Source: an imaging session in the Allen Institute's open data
# The eye picks the cells and running sets the gain: upper-layer visual cortex in a restless mouse

A head-fixed mouse watching the same picture flash again and again seems to be receiving a constant stimulus. This mouse was not. Every several seconds its eye jumped about six degrees sideways and then slid back, and for the excitatory neurons of its primary visual cortex that was a large event. Cells that fired strongly to a picture at one eye position fell silent at another, and other cells took over. In the well-driven neurons, nearly a fifth of what looks like unreliability followed the position of the eye.

The mouse also ran and stopped hundreds of times, which allows two influences to be compared in the same cells. Eye position helped decide which neurons answered a picture. Running roughly doubled how strongly they answered, and left the identity of the picture intact.

## The circuit and the experiment

The neurons lie 175 micrometres deep, in layer 2/3 of the primary visual cortex (V1). Excitatory cells in this layer receive thalamic signals largely by way of layer 4, excite one another, and project to higher visual areas. Each has a receptive field, a patch of retina within which it is sensitive to a particular arrangement of light and dark. Local inhibitory neurons, not recorded here, keep their firing sparse.

The mouse, a seven-month-old male, had been trained to lick when a repeating picture changed. On this day the spout was withdrawn and it only watched. The eight natural pictures were fairly new to it, seen in two earlier sessions. For an hour, a picture appeared for 250 milliseconds every 750 milliseconds. The picture changed 352 times, and 186 flashes were omitted. Five minutes of grey screen came before and after, and a short film closed the session.

Activity was measured with the slow calcium indicator GCaMP6s, so "response" means firing inferred from calcium, after subtracting the glow of surrounding fibres (the neuropil). That glow rose about 80 milliseconds after a new picture appeared, confirming the timing. Of 376 usable cells, 254 (68%) distinguished the pictures by a conservative test. Most numbers below concern the 162 strongly driven ones, whose best picture evoked a median 6.5 times as much activity as a middling picture. The rest were not all blind: 35 of the 122 cells that failed the test responded reliably to the film.

## 1. A few degrees of eye position switch cells on and off

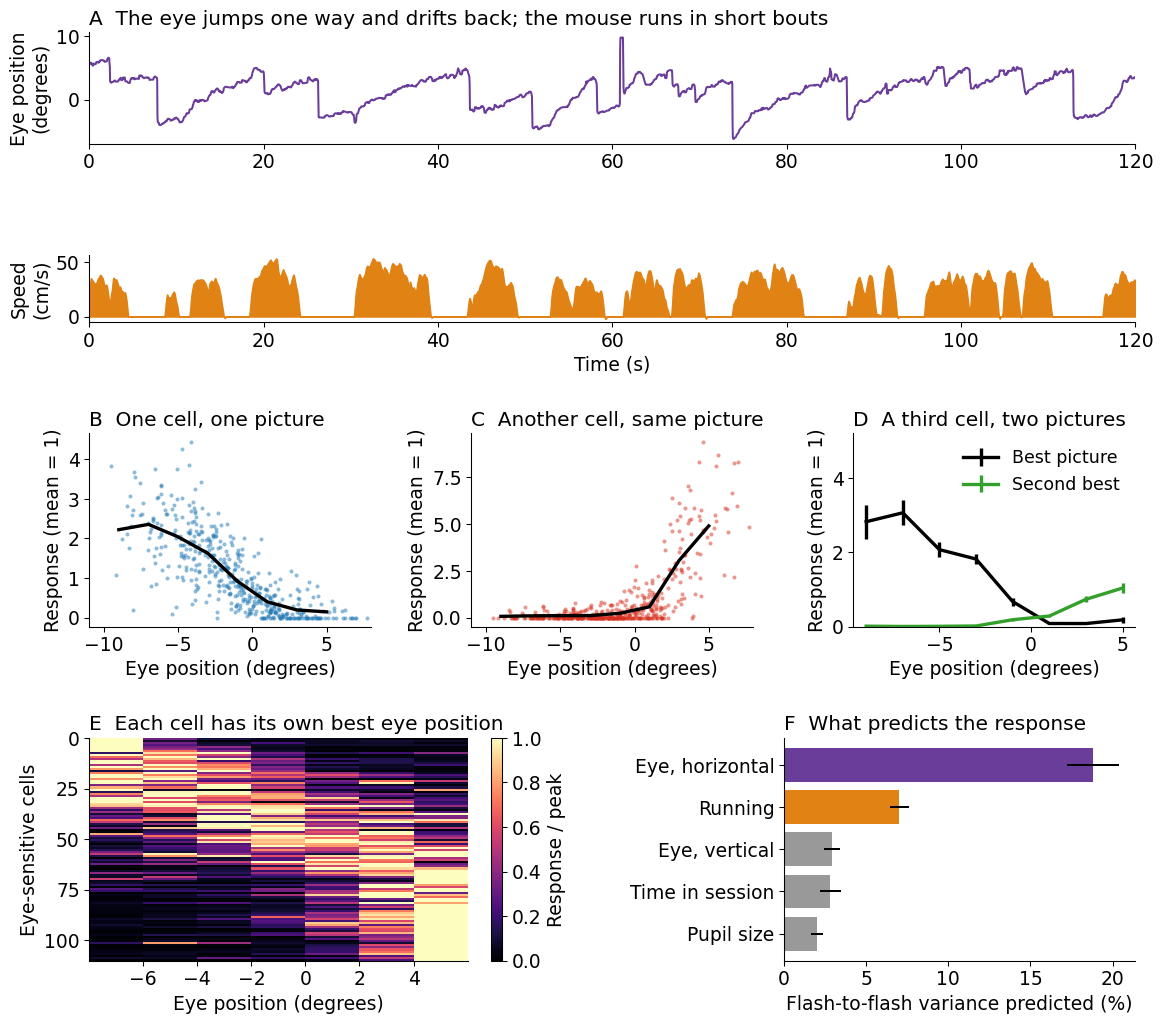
The eye traced a sawtooth (panel A). It made at least 400 saccades, or rapid jumps, during the hour. Their median size was 5.8 degrees and 89% went the same way, with a slow drift back in between. The eye spent nine tenths of its time within a range about 14 degrees wide and 5 degrees high. These angles assume standard eye and camera dimensions and are approximate.

In 110 of the 162 driven cells (68%), the response to the best picture depended on horizontal eye position, beyond what running, pupil size or elapsed time could explain. Between the two outer quarters of the eye's range, about 11 degrees apart, the median driven cell's response changed 3.9-fold, against 1.3-fold expected by chance. Of the 89 cells that changed more than threefold, 56 favoured one end and 33 the other. Some cells peaked in the middle (panels B, C and E). Gains and losses nearly cancelled, so total activity differed by only 6% between the ends.

On held-out trials, with the largest responses compressed, horizontal eye position predicted an average 19% of a cell's flash-to-flash variance, and 71% in the best case. Running predicted 7%, elapsed time 3% and pupil size 2% (panel F). The lead was not universal. The eye beat running in 101 of the 162 cells, and in the Institute's standard traces, which retain more neuropil, its lead narrowed to 11% against 6%. Across all cells in those traces the two tied.

Two mechanisms could do this. A signal about the eye's angle could turn each cell up or down, whatever it was viewing. Or the movement could simply slide a different part of the picture over the receptive field. The evidence favours sliding. A cell's eye preference for its best picture was highly repeatable across separate trials (correlation 0.94), yet said nothing about its preference for its second-best picture (−0.06). Some cells reversed direction between the two (panel D). On the grey screen, little of the dependence remained. It was also much the same during running and rest, and in both halves of the hour, and sideways movement of the brain did not account for it.

Mouse receptive fields are usually described as ten or more degrees wide, so such sensitivity may seem surprising. But they contain narrower light and dark subregions, and a firing threshold can turn a modest loss of input into silence. That is the probable explanation, although receptive fields were not mapped here.

## 2. The population describes the picture as it falls on the retina

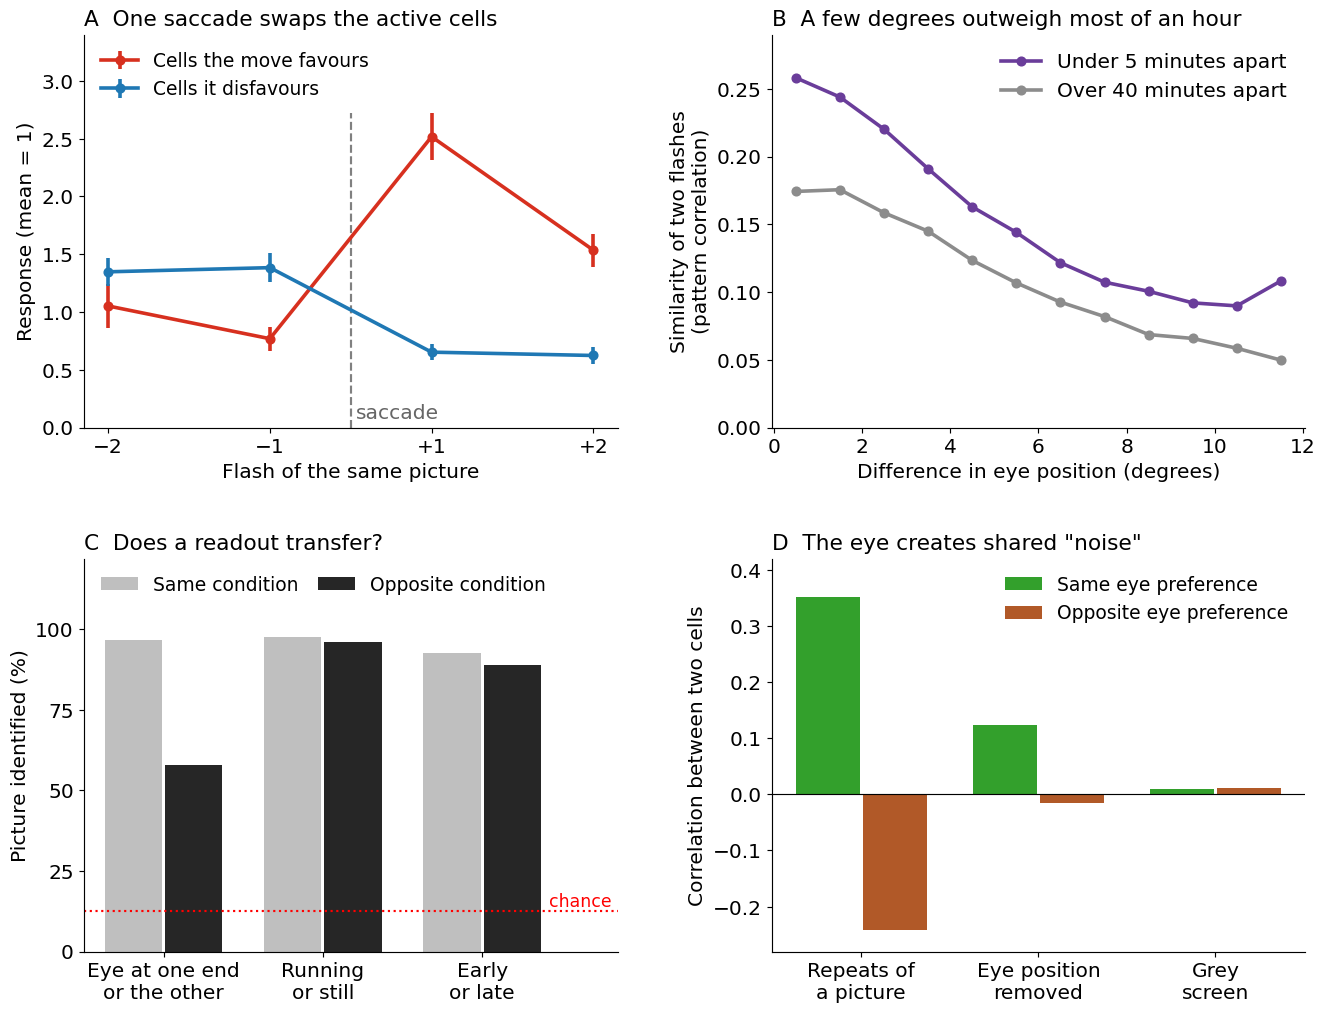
Single saccades give a natural test, because they separate flashes of the same picture that are only about a second apart. Cells expected, from other trials, to favour the new position jumped from 0.8 to 2.5 times their average response on the next flash, then settled to 1.5. Cells expected to favour the old position fell from 1.4 to 0.65 (panel A). Slow changes in the tissue or the microscope cannot do that.

Even a cell's favourite picture was conditional. It matched in 74% of cells between two sets of trials at the same end of the eye's range, but in only 44% between opposite ends. A simple readout of the population, trained at one end, named the picture on 97% of new flashes there and on 58% at the other end (chance is 12.5%). A readout carried between running and rest barely suffered, going from 98% to 96% (panel C).

The information was not lost. A readout trained on a mixture of eye positions scored about 97% at the two ends. And given the picture, one flash's activity revealed the eye's position with a median error of about one degree, against three degrees for a fixed guess. The layer thus carries both what is shown and where it lies. Tolerance to position presumably comes from later cells pooling these different groups.

The pattern of activity also changed with time. With the eye in the same place, two flashes less than five minutes apart evoked patterns correlated at 0.26, and flashes over 40 minutes apart at 0.17. A shift of about four degrees cost as much similarity as those 40 minutes (panel B). The slow remainder could be real change in the circuit, or drift in focus or eye tracking.

## 3. Eye movements make cells look like allies or rivals

Neurons that rise and fall together across repeats of a stimulus are often taken to be wired together. Here, well-separated cells that shared a best picture and a strong eye preference were correlated at 0.35 across repeats. Those with opposite eye preferences were anticorrelated, at −0.24, as though they inhibited each other. Once eye position was accounted for, these values shrank to 0.12 and −0.02. On the grey screen both kinds of pair sat at 0.01 (panel D above).

These apparent teams and rivalries were therefore mostly imposed by the moving eye. They had no visible map, since allies lay no closer together than opponents. Across all driven pairs sharing a best picture the two signs cancelled, leaving a small average correlation (0.08), about half of it linked to running. In marmoset V1, a preprint reports that fixational eye movements explain nearly all shared variability (Ressmeyer and colleagues, 2026, bioRxiv).

Activity without a stimulus was sparse: 112 cells produced no clear calcium event in over nine minutes of grey. Cells that were busier on grey tended to be busier during pictures (rank correlation 0.55), which may reflect excitability or just signal quality. But cells sharing a best picture were no more correlated on grey than other pairs, within chance (0.011 against 0.009). Other work shows that similarly tuned cells connect preferentially, and this session does not refute it. The grey-screen correlations barely repeated between the two periods, so weak spontaneous assemblies could have been missed.

## 4. Cells take turns through each flash and its aftermath

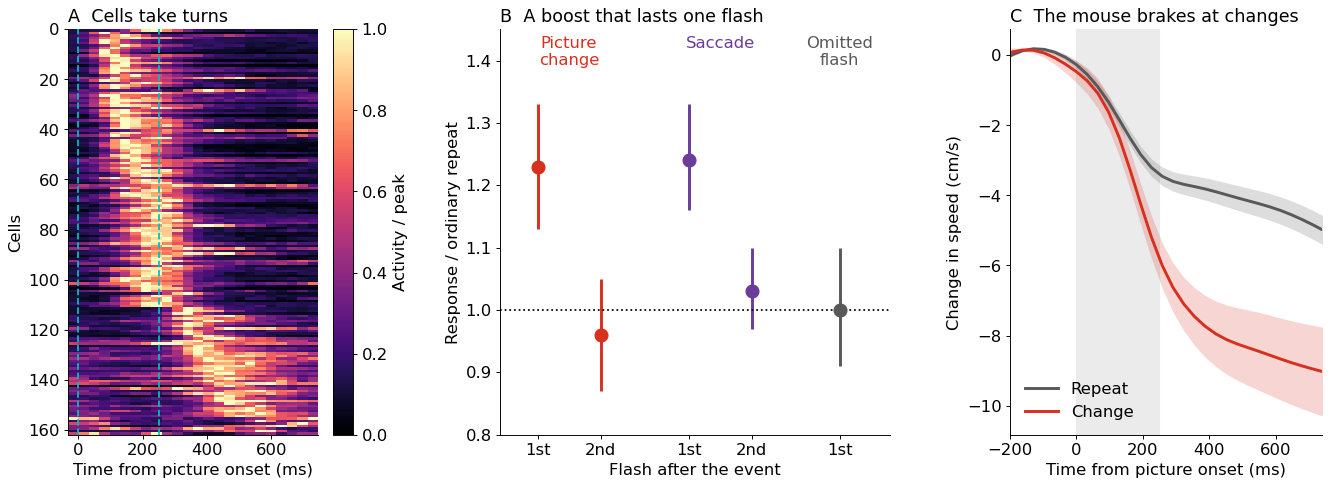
A quarter-second picture produced about half a second of ordered activity (panel A, where dashed lines mark the picture and the order comes from separate trials). A third of the driven cells, 53, peaked within 170 milliseconds of onset. Another 60 peaked around the end of the picture. The last 49 peaked after 330 milliseconds, when the screen was already grey again. Each cell kept its place, with a median difference of about 30 milliseconds between independent sets of trials.

The late cells were selective for pictures too, and as a group they began abruptly, roughly 60 to 90 milliseconds after the picture vanished. That resembles the delay of the early cells after it appeared. They are probably responding to the disappearance, which is itself a patterned change of light on the retina.

This sequence did not run by itself. When a flash was omitted, the cells tuned to the missing picture fell to about a tenth of their usual response, their average level during the other seven pictures. That was still about twice their level when other pictures were omitted, but so faint a trace cannot be told apart from the slow decay of calcium.

## 5. A saccade boosts the response as much as a new picture does

The first flash of a new picture evoked 1.23 times the response to an ordinary repeat at the same eye position and running state (95% interval 1.13 to 1.33). By the second flash the advantage was gone, at 0.96, and a dozen further repeats brought little more decline. The average hides variety: 26 cells reliably preferred the first flash, while 10 grew stronger with repetition. The flash after an omission had no clear boost (panel B).

A stronger first response is the standard signature of adaptation, although one skipped flash did not restore it. Modelling of the same task suggests that synapses weakened by recent use can hold the memory needed to detect a change (Hu and colleagues, 2021, PLoS Computational Biology).

Less expected was that the first flash after a saccade, with the picture unchanged, was boosted by the same amount: 1.24 (1.16 to 1.33), falling to 1.03 on the next flash. Saccades often accompanied the start of a run, but the boost remained at 1.19 when the mouse was steadily running or steadily still. The strength of this population's response is therefore an ambiguous sign that the world has changed.

The tempting explanation is that a saccade moves the picture onto fresh, unadapted inputs. That may not be the whole story. Cells newly brought into play gave about 1.3 times their expected response, not reliably more than cells already being driven (1.2). Saccades on the grey screen also raised activity, by about 30% of its low resting level, although the screen's edges still moved across the retina. Mouse V1 is known to receive a non-visual saccade signal from the pulvinar, a higher thalamic nucleus (Miura and Scanziani, 2022, Nature). A mixture of that signal and release from adaptation is a reasonable guess.

The mouse itself still registered the changes, with nothing to gain. When already running, it slowed by 8.0 centimetres per second after a change, against 4.1 after a repeat, when bouts often ended anyway (panel C). The difference emerged within about 200 milliseconds. It could be a remnant of the trained habit of pausing to lick, or an orienting reflex.

## 6. Running doubles visual gain, and sprinting adds nothing

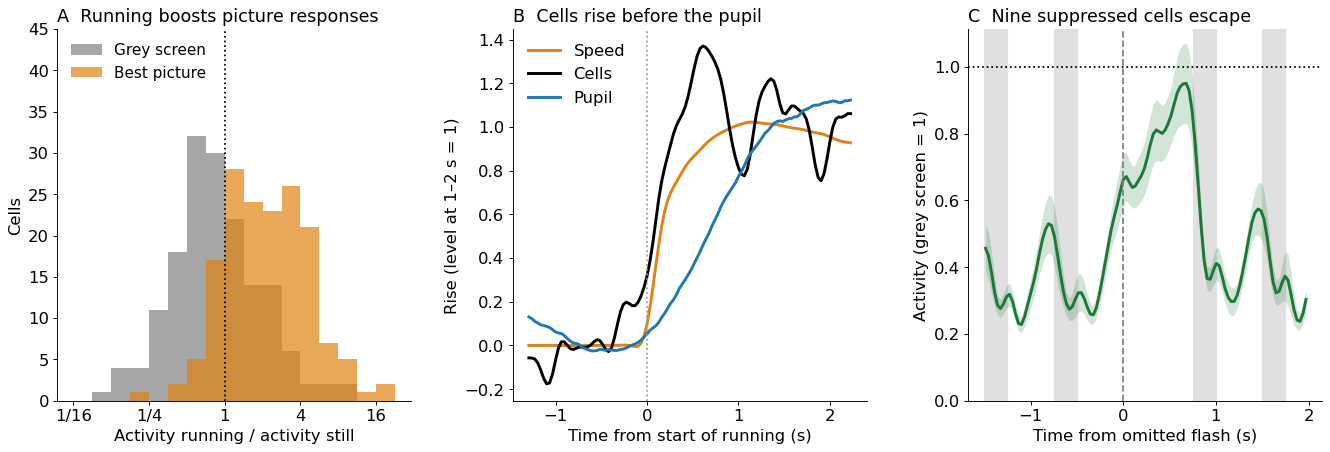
The mouse ran for 55% of the hour, in 345 bouts with a median length of 4.5 seconds, typically at about 30 centimetres per second. At matched eye positions, running multiplied the median driven cell's best response by 2.2 (panel A), or by about four if only large calcium events are counted. Individual cells differed widely, the middle half spanning 1.2 to 3.8. The increase was reliable in 102 of the 162 cells, and only two were reliably reduced. Summed over all cells and pictures, activity rose 1.5-fold.

The gain levelled off early. It was 1.6 below 15 centimetres per second, mostly during starts and stops, but responses at 38 were the same as at 22 (ratio 1.00). The effect was also quick. Activity was halfway to its running level about 0.1 seconds after the wheel began to turn, whereas the pupil took 0.7 seconds (panel B). Saccades may contribute to that early rise. The gain was still 2.1 when pupil size was matched, so slow arousal is an unlikely sole cause, although the sluggish pupil would miss faster arousal signals.

In the driven cells, running needed something to amplify. On the grey screen, their median activity while running was 0.84 of that at rest. The neuropil agreed, brightening by 4% with running during pictures and by no more than about half a percent on grey. This also argues against a movement artefact, which should not depend on the screen.

Other work has likewise found that running's effect on excitatory cells depends on visual input (Pakan and colleagues, 2016, eLife). A popular account has running recruit one class of interneuron, VIP cells, which silence other inhibitory cells. That study found the account too simple, since several inhibitory classes became more active with running during vision. The present session shows a fast, roughly multiplicative gain, but cannot say whether it arises in the cortex or is inherited from the thalamus.

## 7. A few cells prefer the blank screen, and can pass for omission detectors

Nine cells (2.4%) were suppressed by the stream of pictures, judged against both grey periods. The near silence of most cells makes this a lower bound. Pictures held them to about a third of their grey-screen activity. They supplied at least 13% of all activity on the grey screen, three to four times their share during pictures, but more than half of that came from one very active cell. They were not simply cells of quiet rest, because running at least tripled the grey-screen activity of about half of them.

Their average rhythm was the inverse of the majority's (panel C, where grey bars mark pictures). Each flash pushed them down, and they began to recover late in the gap. When a flash was omitted, the recovery simply continued in most of them. The group's activity doubled relative to the preceding flash and approached its grey-screen level just before the next picture cut it off.

Such a ramp could be read as a signal of violated expectation, and VIP interneurons do ramp up during omissions of familiar pictures in this task (Garrett and colleagues, 2020, eLife). For these nine excitatory cells, release from picture-driven suppression is enough, since as a group they did not overshoot their resting level. A wider search found 17 cells more active during an omission than during the preceding flash, six of them from this group, though large calcium events showed such a rise in only three cells. The typical one stayed near its grey-screen level and a few reached about twice that, so a genuine omission response in a handful of cells remains possible.

## What this session adds

These results come from one patch of cortex in one restless animal, and the links to behaviour are correlations. A mouse with a steadier eye would presumably show less of the main effect, and nothing here isolates the role of the pictures' novelty or of the missing reward.

Within those limits, the picture and its retinal position select the active cells, each cell has its own moment in the flash, recent history adds about a quarter, and running doubles the result. Even together, the measured influences predicted only 28% of the average driven cell's flash-to-flash variance. But the largest identified share came from movements of the eye.

